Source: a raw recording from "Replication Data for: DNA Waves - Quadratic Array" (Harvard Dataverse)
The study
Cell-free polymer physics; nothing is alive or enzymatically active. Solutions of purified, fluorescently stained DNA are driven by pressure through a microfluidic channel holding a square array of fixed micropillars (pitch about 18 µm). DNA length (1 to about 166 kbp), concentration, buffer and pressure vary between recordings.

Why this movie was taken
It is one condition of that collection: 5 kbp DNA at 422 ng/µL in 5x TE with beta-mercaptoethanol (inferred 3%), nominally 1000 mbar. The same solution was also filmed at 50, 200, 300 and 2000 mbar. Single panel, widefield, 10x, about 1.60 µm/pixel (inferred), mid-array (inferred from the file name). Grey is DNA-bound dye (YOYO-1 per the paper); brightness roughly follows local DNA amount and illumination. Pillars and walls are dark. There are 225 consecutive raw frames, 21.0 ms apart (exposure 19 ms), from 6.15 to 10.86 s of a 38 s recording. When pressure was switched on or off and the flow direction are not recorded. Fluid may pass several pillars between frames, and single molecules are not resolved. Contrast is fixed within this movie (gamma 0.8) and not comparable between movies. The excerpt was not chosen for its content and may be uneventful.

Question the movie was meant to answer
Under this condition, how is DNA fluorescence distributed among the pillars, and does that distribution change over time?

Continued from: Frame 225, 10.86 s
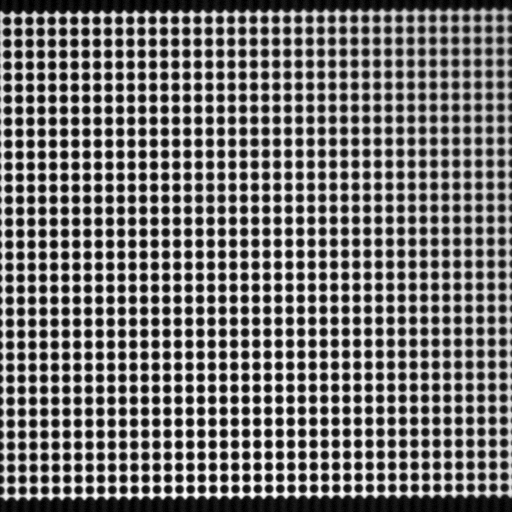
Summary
This cell-free system is a solution of purified, YOYO-1-stained 5 kbp DNA driven through a lattice of fixed pillars. Flow through the roughly 4 µm openings shears and stretches the coils. If they relaxed too slowly, stored elastic stress could destabilise the flow and, in related work with 48.5 kbp DNA, gather molecules into concentration waves (PMC10893274, PMC10603618). By my estimate, the 5 kbp coils are only a few tenths of a micrometre wide, overlap weakly at 422 ng/µL and relax within milliseconds, so that feedback should be weak.

The solution was flowing. Two faint DNA-rich threads, each confined to one lane between pillar rows, entered from the right and left at the left: one at 8.31 to 8.36 s, moving at about 18 to 19 mm/s, and one at 8.59 to 8.65 s, at about 15 mm/s. They carried only a few percent excess signal, and the second was followed by a slightly depleted stretch. Fluid therefore passed some 20 pillars per frame and crossed the field in about 50 ms. Around these events the gaps stayed almost evenly filled from 6.15 to 10.86 s, with no wave, front or cap of DNA around pillars. At this speed a 5 kbp coil passes a pillar about as fast as it relaxes (Deborah number around one), whereas 48.5 kbp DNA would be near a thousand.

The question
DNA fluorescence is spread evenly among the pillars, apart from fixed shading toward the right, and shows no pattern visible by eye that develops over 4.7 s. Two small changes lie beneath that evenness: the passing threads, and a slow drift of about 0.1 to 0.3% in broad bands parallel to the flow, with lanes toward both side walls gaining slightly and some mid-channel lanes losing slightly. The frames at 6.15, 8.44, 9.68 and 10.86 s show the even state, and those at 8.59 to 8.65 s show the second thread when compared with the average. The movie answers the question clearly for this excerpt, but only partly for the condition, because it covers 4.7 of 38 s. Blur within an exposure, differences through the depth and thin depleted layers at pillars could remain hidden.

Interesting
At 2000 mbar the same solution does become uneven: bands parallel to the flow change by up to about 3% within a similar 4.7 s, while at 50, 200 and 300 mbar lane-to-lane differences in that change stay within about 0.3%. The weak banding at 1000 mbar may be the first sign of that behaviour. I am fairly sure of the measurements, less of the cause: sorting by elastic stress, or uneven solution arriving from upstream. Imaging the inlet and the array together would separate these.

The threads may be DNA aggregates or poorly mixed parcels. I am confident that they move with the flow, but unsure what they are. Filtering the sample, or adding tracer beads and a shorter exposure, would help.

A tiny bright speck beside a pillar above the centre stays put for the whole excerpt while solution streams past in the neighbouring lane, so it is lodged. It is absent at this spot in the 50 mbar recording, which argues against a pillar flaw. No DNA visibly gathers around it, and I am unsure it is DNA; a DNase rinse would tell.

The DNA signal does not fade (it changes by about 0.1%), most simply because flow renews the molecules, perhaps helped by beta-mercaptoethanol. The weaker signal toward the right is nearly the same in the 50, 200 and 300 mbar recordings, so it belongs to the optics or the channel, not to a DNA pattern of this flow. A uniform dye in the same device, imaged after shifting the stage, would separate these two.

